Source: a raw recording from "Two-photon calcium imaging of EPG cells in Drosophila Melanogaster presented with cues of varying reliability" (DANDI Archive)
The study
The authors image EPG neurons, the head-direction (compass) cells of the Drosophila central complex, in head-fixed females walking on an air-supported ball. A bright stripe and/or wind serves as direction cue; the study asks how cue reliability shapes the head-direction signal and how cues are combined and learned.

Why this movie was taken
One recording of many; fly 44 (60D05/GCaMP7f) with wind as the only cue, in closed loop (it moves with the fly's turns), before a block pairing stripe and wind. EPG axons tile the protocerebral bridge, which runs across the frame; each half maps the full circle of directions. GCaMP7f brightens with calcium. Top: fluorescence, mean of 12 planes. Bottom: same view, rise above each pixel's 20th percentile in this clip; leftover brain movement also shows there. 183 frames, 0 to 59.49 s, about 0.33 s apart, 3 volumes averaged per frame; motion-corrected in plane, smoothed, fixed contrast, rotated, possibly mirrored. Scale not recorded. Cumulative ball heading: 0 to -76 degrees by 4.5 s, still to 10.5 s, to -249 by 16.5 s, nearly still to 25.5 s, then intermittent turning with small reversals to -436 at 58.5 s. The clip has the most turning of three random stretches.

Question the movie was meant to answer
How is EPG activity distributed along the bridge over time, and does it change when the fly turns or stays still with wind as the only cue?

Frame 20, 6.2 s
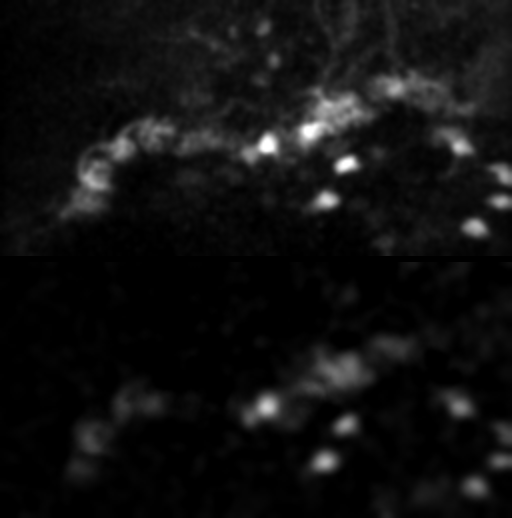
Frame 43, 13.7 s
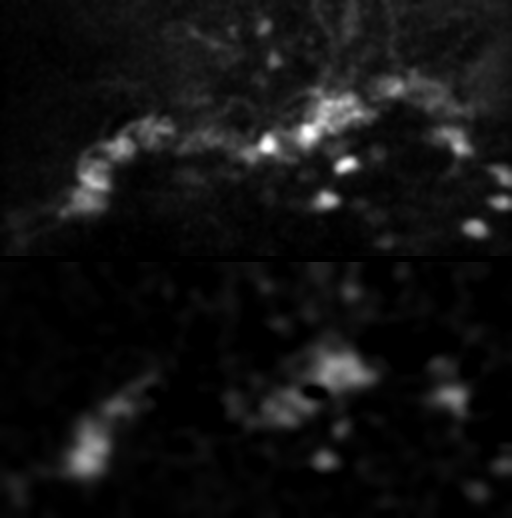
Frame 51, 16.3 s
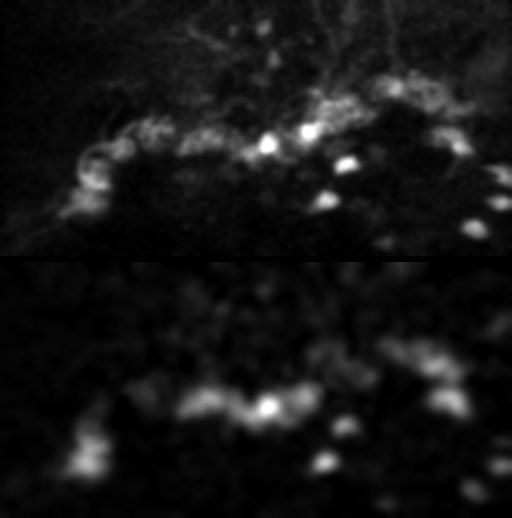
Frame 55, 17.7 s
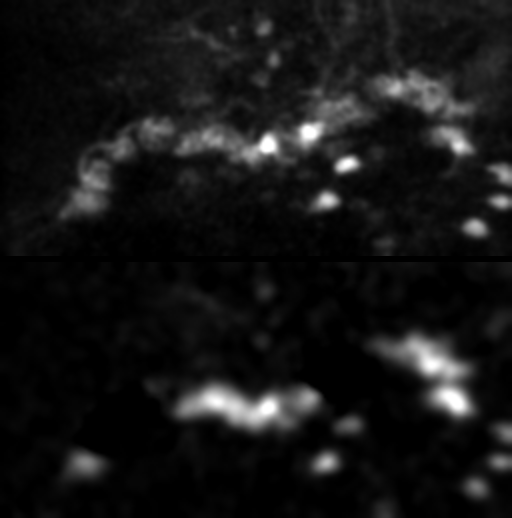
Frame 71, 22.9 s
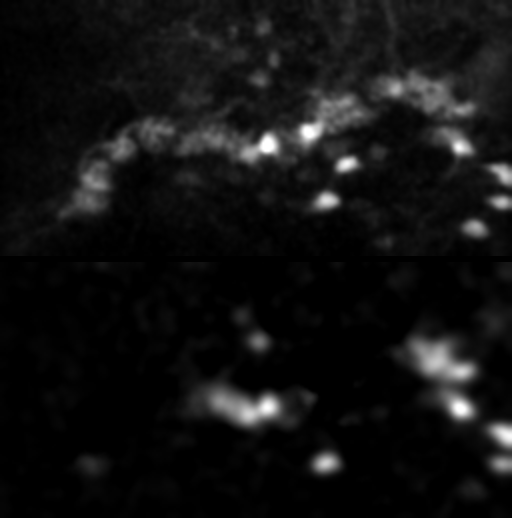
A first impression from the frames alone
The bump sticks through about 100 degrees of turning, then changes sides by handover instead of rotating. Seen: from 11.8 to about 14.4 s both copies stay within about half a glomerulus of the old site. At 15.0 to 16.3 s old and new groups are active together, and by 17.7 s the opposite side has won. The final change is about half the circle, near the ball's 175 degrees, but two to three seconds late. Inference: the turn may have been integrated elsewhere or stored as subthreshold drive, or a sensory anchor held the bump until competing input exceeded it. Slow GCaMP7f decay cannot explain why the new site was not lit earlier.

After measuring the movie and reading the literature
Fly compass sticks, then switches sides once
Once, in one fly given only wind as a direction cue, the compass activity stayed nearly still through about 120 degrees of turning, then became weak and broad and reappeared on the opposite side within about two seconds; whether it jumped or swept there could not be told.

A fly's compass neurons should shift their patch of activity along the bridge as the fly turns. The first reader said that in this wind-only recording the patch stuck through about 100 degrees of turning, then switched sides by handover rather than rotating. The deciding test, single unaveraged volumes, could not be run.

The sticking is seen, in one event: 1 of 24 turns of 60 degrees or more across six movies. Between 11.8 and 15.0 s the patch stayed near one phase while the ball turned 118 degrees. Centroids that ignore the ring map agree. Old-site brightness rose again near 14-15 s, and a simulated perfect tracker with one-second decay would have moved about 86 degrees, so slow indicator decay did not produce it. Brain motion, repeated frames and saturation are excluded.

The switch is real, but its form is not settled. From about 14.7 to 16.7 s activity was broad and old and new sites were lit together. The average direction moved opposite to the turn, but a pure crossfade between the two sites gives the same path and the same bootstrap result, so that direction means nothing. The crossfade match favours the reader's handover. Three results count against a pure one: a small excess beside the old site, about 10 degrees of drift in the right half, and a lower fit error for a single backward bump, on templates with almost no support there. A forward sweep of one second or more is disfavoured. One of 0.3 s, blurred by calcium decay and averaging of three volumes and twelve planes, would look much like the data. Excerpting also matters: wind position and unsmoothed heading are absent, and heading is sampled every 1.5 s.

The cause is inference. The compass had gone dark while the fly stood, relit at its stored site, failed to follow the turn, and a late input at a distant site then won. This fly's tracking was worse with wind than with stripe (0.57 against 0.88), yet it followed a later 64-degree turn. A lagging nozzle or ball slip is not excluded.

It did not repeat as a whole in 0 of 5 other movies. Vector collapse occurred in 5 of 24 turns, three in fly 40 and one in fly 33 besides this one. Fly 40 also had one stuck episode, in a poorly tracking movie.

The source paper, in passages read, does not describe this and drops poorly fitted time points. The nearest opened work predicts sticking in small ring networks. What is left as new is one example.

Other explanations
(1) Very fast forward sweep (<=0.3 s) hidden by calcium decay and 3-volume averaging: about 15%. Simulation of a 0.3-s forward sweep gives the same net -152 deg vector path, vector ratio 0.19 (bootstrap of data: 0.08-0.33) and 270-group maximum 0.36. A 1-s forward sweep gives +207 deg, so a slow one is disfavoured.
(2) Backward sweep: about 10%. For: lowest fit error (7.9), 135-deg excess. Against: vector direction is not evidence; simulated backward sweeps of 0.3-2 s give vector ratios 0.30-0.49, mostly above the data (median 0.22, 5-95% 0.08-0.33).
(3) Old bump drifting slightly, then handover: about 10%; fits the residuals and right-half drift.
(4) Wind nozzle lag or stall: about 10%; nozzle position not in the clip. The paper's 0.4-s shift time makes 3 s unlikely.
(5) Clock error of 2-3 s: about 4%; relighting matches turn onset within the 1.5-s sampling; whole-clip best lag 0.3 s but shallow.
(6) Ball slip: about 5%; untestable.
(7) Indicator decay, motion or display artefact for the sticking: about 1%.

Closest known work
Nearest opened: PMC11537979 Noorman 2024. Its theory says a small ring network can hold a bump below a threshold velocity; its flies in darkness showed no such failure. Same: a stuck bump. Left as new: one example, during turning of about 40 deg/s with wind, followed by a switch.
PMC12321575 (opened): same data source; cue-dependent accuracy and bump width; no single-turn sticking in the passages read.
PMC5440168 Turner-Evans 2017 (opened): EPG bump tracks turns in darkness with drift and larger slow mismatches; P-EN lag about 0.12 s. Differs: no multi-second hold and switch in the passages read.
PMC10060160 (opened), mouse head-direction cells: reset after 90-deg cue shifts with network gain changing. Differs: mouse, imposed shift.
PMC11365315 (opened): model with winner-take-all between strongly conflicting cues. Differs: model only.
Kim 2017 was not found as an open paper; Seelig & Jayaraman 2015 (PMC4704792) is not open. From memory both bear on jumps between distant cues; a lead, not a test.

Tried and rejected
Claim of movement against the turn: withdrawn, since a pure crossfade reproduces the vector path and bootstrap. Free-width von Mises fits: R2 about 0.4 mid-transition. Exponential fit of old-site decay: no usable time constant. Speed-to-activity cross-correlation as a clock test: weak peak (0.26). Pixel-PCA phases agree with arc-based phases, but share the vector-averaging limit. Held-out steady frames for the 135-deg excess: baseline unsteady after 20 s (down to -0.43), so the excess is weak evidence. Bright cell-body-like spots near the midline were excluded from group, template and bootstrap analyses. Single volumes were not available.

